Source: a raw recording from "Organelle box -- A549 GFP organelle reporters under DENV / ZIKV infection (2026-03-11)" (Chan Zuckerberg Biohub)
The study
Live A549 human lung adenocarcinoma cells, each well carrying one GFP-tagged organelle marker, were imaged in 3D every 6 h on a spinning-disk confocal: two uninfected replicate wells, one with dengue virus and one with Zika virus. For this marker there are 9 dengue, 9 Zika and 18 uninfected fields.

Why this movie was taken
It is one field of the dengue well (C1) in a collection recording organelle markers with and without infection; it was not chosen for what it shows. Left: GFP-tagged MAP1LC3B, a marker for autophagosomes, as a maximum projection that may not span the cells' whole depth; gamma 0.7, fixed contrast, brightest parts can saturate. Right: label-free phase of the same field, one plane. 0.353 µm per pixel. Four frames, at 0, 6, 12 and 18 h after the first; filming began a few hours after virus was added, exact delay and dose not given. No channel reports which cells are infected. Cells can move, divide or detach unseen between frames. Bleaching, drift and focus are uncorrected. Fields of one well may overlap and are not independent replicates.

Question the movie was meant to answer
In a dengue-exposed well, do the level and distribution of GFP-MAP1LC3B, and the cells' number and shape, change over 18 h, and if so how?

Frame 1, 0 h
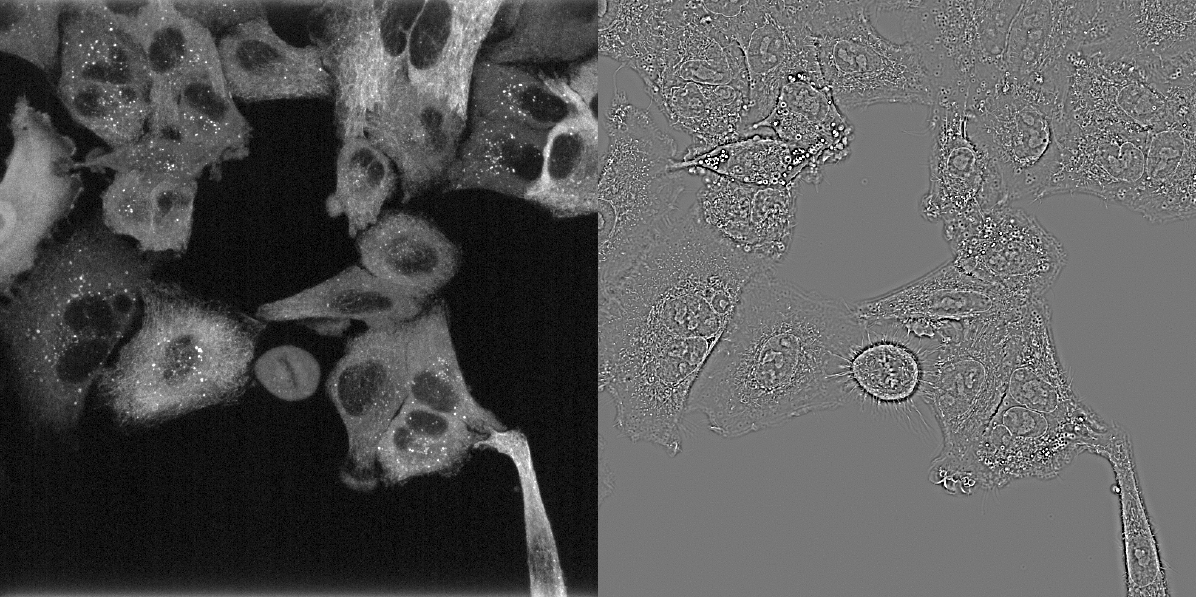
These A549 lung carcinoma cells carry GFP-MAP1LC3B, which reports the autophagy machinery. LC3 normally waits as a soluble cytosolic pool. When autophagy starts, it is conjugated to phosphatidylethanolamine on growing autophagosome membranes, so the diffuse signal condenses into puncta that disappear as lysosomes degrade the contents. More puncta can therefore mean faster formation or slower clearance. In other work, dengue induces autophagy, including lipid-droplet breakdown, and can alter later flux; this movie asks whether puncta, total signal or cell state shift over 18 h.

At this first time point, hours after virus addition, the population looks viable and is still dividing. Most cells are flat and spread, in patches separated by open substrate. One rounded cell is in metaphase: its chromosome plate excludes the marker as a dark bar, and phase shows retraction fibres anchoring it; it has few puncta. Several interphase cells hold scattered or juxtanuclear puncta, consistent with basal autophagy, while neighbours are almost purely diffuse. Total signal also varies widely, probably through unequal expression and cell thickness. In a few cells LC3 looks fibrous, probably reflecting its known microtubule association. One large cell contains two big nuclei and a smaller nuclear body. None of this identifies infected cells.

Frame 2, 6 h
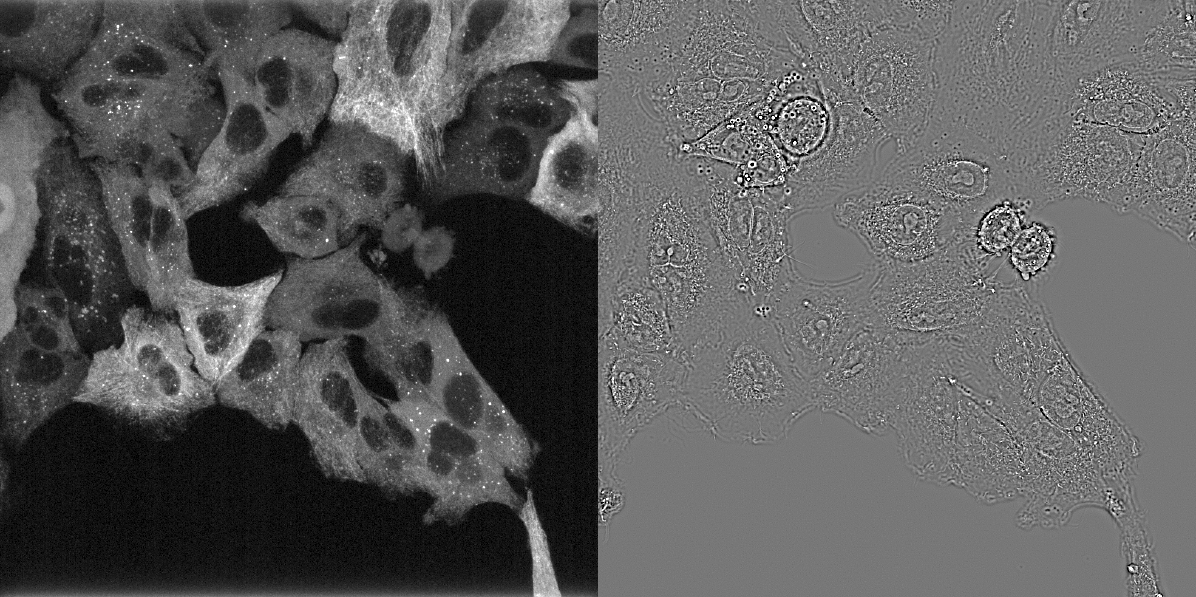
The population is still growing and migrating, with no clear shift in autophagy so far. Cells have spread into the open substrate and joined patches that were separate, leaving only a small gap between them. Two rounded, touching cells are probably daughters finishing division, though their rough outlines leave early death possible. The metaphase cell is gone from its place, so it has probably divided and its daughters re-spread; six hours is ample, but they cannot be traced. Two bright, fibrous cells now lie where one did, perhaps its progeny.

That bright cell's large juxtanuclear puncta are no longer seen; its likely successors hold smaller, scattered ones. Clearance, or dilution and dispersal at division, could explain this. Elsewhere puncta remain as uneven as before; their density per cell area dips slightly, as it also does in uninfected fields over the same interval, so the dip is not a dengue effect. In the upper-left patch, phase shows a rounded cell full of refractile droplets, where two compact, droplet-laden cells lay at 0 h. One of them has probably rounded up, for mitosis or through injury. Only a dim, smooth LC3 profile lies beneath it, so much of it may sit above the projected depth. Nothing here points specifically to dengue.

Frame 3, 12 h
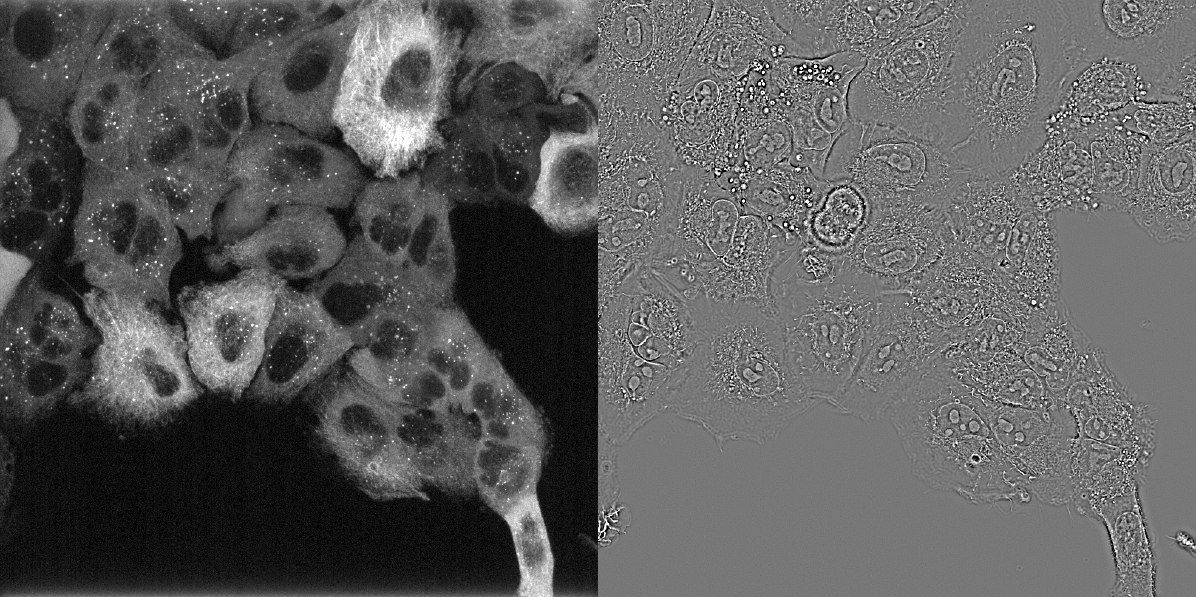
The population keeps closing up: migrating cells have reduced the central gap to a slit. The paired round cells are gone, and flat cells with two adjacent nuclei lie near their former place. This favours completed division and re-spreading over the early death left open before, though they cannot be traced.

Discrete LC3 puncta are more numerous than at 6 h in several cells, including the upper-left patch, but their density per cell area has only returned to about its 0 h value there and is barely above it across the field. This is fluctuation in autophagosome load rather than a clear induction, and diffuse signal shows no general rise. One upper-left cell does hold a small, bright juxtanuclear cluster. Some neighbours remain nearly puncta-free.

The brightest upper cell is more compact, so thickening may explude none of its LC3 turnover but much of its gain in brightness. Refractile droplets, already packed into compact cells of the upper-left patch at 0 and 6 h, are now spread through flatter cells there, one dense group lying beside the LC3 cluster; they could be lipid droplets or vacuoles, but are unlabelled. The droplet-filled round cell is gone from its place, so it has probably re-spread. Another rounded cell, about 35 µm away, lacks obvious droplets and is slightly constricted, perhaps dividing, over a dim, smooth LC3 profile. There is no widespread cell loss.

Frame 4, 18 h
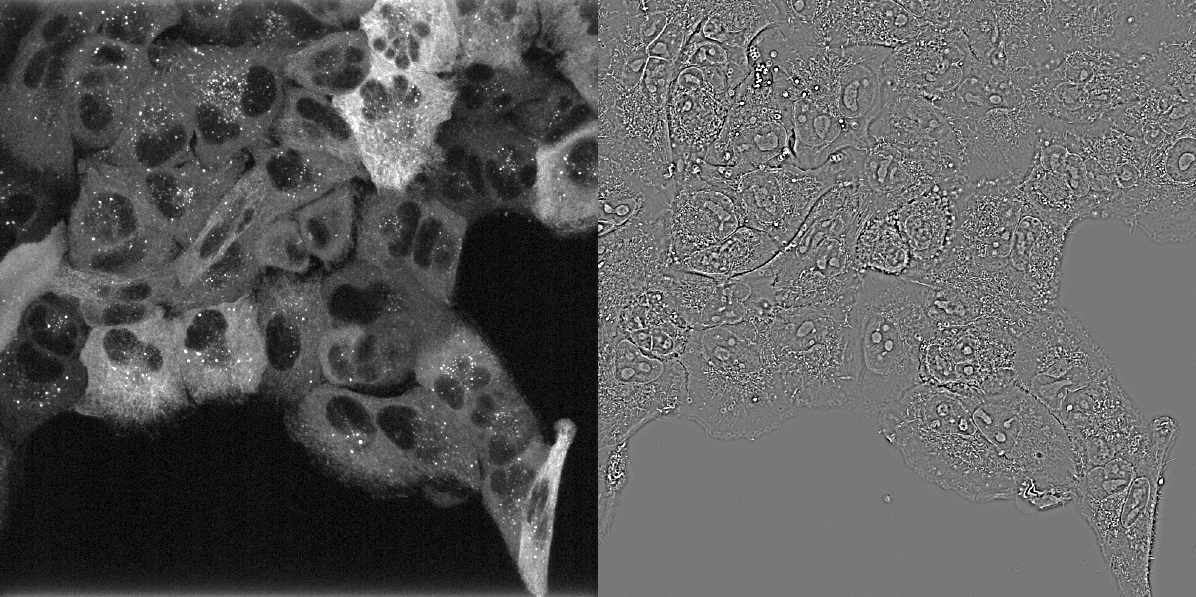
LC3 puncta have become strikingly concentrated in one upper-left cell, where dozens crowd beside and between two nuclei; a smaller cluster lay there at 12 h. Autophagosomes normally travel along microtubules toward perinuclear lysosomes, so this could reflect more formation, inward transport or stalled degradation. A few other cells hold smaller juxtanuclear clusters, and dozens of puncta now stand out in the brightest upper territory, where fibrous LC3 dominated before. Puncta per cell area are about a tenth above 12 h, whereas diffuse signal shows no general rise, so the response is cell-specific.

Migration and probably division have nearly sealed the central gap. The rounded cell is gone; two compact, adjoining cells lie about 25 µm from its former place and could be its daughters, or those of a flat cell that lay where one of them now is. The brightest territory contains two clusters of dark, lobed compartments instead of one oval nucleus. Phase shows nucleolus-like bodies in some of the lower cluster, favouring multilobed nuclei there, perhaps after faulty mitosis; vacuoles remain possible in the upper one. An uninfected field shows similarly fragmented nuclei, so they need not reflect dengue.

Refractile droplets are less widely scattered in the upper-left cells, though a packed group remains. Lipophagy is possible, but movement or focus could also explain it. Cells remain mostly spread, without widespread death.

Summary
GFP-MAP1LC3B reports autophagy as a shift from diffuse cytosolic LC3 to puncta, mostly lipid-conjugated LC3 on autophagosomes. Puncta number reflects formation minus lysosomal clearance. At 0 h, these A549 cells were mostly spread, in separate patches; one was in metaphase, and basal puncta varied greatly between neighbours. By 6 h, cells had spread or migrated into open substrate and joined the patches. The metaphase cell was gone from its place, and a touching round pair elsewhere probably represented late division. By 12 h, flat cells occupied the pair's former area, the central gap had narrowed, and puncta density, after a slight dip at 6 h, was back near its starting value. By 18 h, the gap was nearly sealed, one upper-left cell held a dense juxtanuclear crowd of puncta, and puncta stood out in the brightest cells, while many neighbours had few. Diffuse LC3 showed no general rise. The population thus kept growing, while autophagosome load rose modestly and unevenly, mainly late, through more formation, slower clearance or both.

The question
Partly. Puncta distribution changes: many are already present at 0 h, and their density per cell area ends about a fifth higher at 18 h, much of it in a few cells. Mean LC3 signal per cell area stays within about 5% of its starting value; bleaching, focus and cell thickness limit that comparison. Cells cover about 56% of the field at 0 h and 71% at 18 h, and their number appears to rise, through immigration and probably division. Most remain flat but become more closely packed, without widespread rounding or loss. Four uninfected fields fill up at least as much, so spreading and growth are not a dengue effect. Their puncta density falls by about 8 to 37%, whereas a second field of the dengue well rises slightly. That hints at a difference but does not show that dengue causes it: infected cells are unmarked, the dengue fields share one well, and densities differ between fields.

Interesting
1. The brightest upper cell has one oval nucleus at 12 h, but two clusters of lobed, marker-excluding compartments occupy its territory at 18 h. Nucleolus-like bodies in the lower cluster favour multilobed nuclei, possibly from faulty mitosis; vacuolation or arrival of another cell is an alternative, especially for the upper one. Similar fragmented nuclei occur in an uninfected field, so virus is not needed to explain them. Confidence is moderate for lobed nuclei below, low for cause. Frequent imaging with a DNA and nuclear-envelope label would decide.

2. Strongly expressing cells often show fibrous LC3, with puncta hard to see in the brightest one at 12 h; by 18 h its territory shows dozens. LC3 may bind microtubules when abundant and later move onto autophagosomes, or bright diffuse signal may hide puncta; replacement by other cells is also possible. Confidence is moderate for the pattern, low for cause. Tubulin co-labelling, nocodazole and a lipidation-deficient LC3 would test this.

3. Refractile droplets fill compact upper-left cells from 0 h, spread through flatter cells there at 12 h, and are less widely scattered at 18 h, when LC3 clusters in that region. A dense droplet group lay beside the small LC3 cluster at 12 h. Dengue-induced autophagosomes associate with lipid droplets in other cell lines [PMC3185800], but movement or focus could explain the change, a packed group remains, and uninfected cells can also be droplet-rich. Confidence is low. A lipid-droplet dye, lysosome marker, bafilomycin and viral-antigen staining would test droplet delivery and any link to infection.

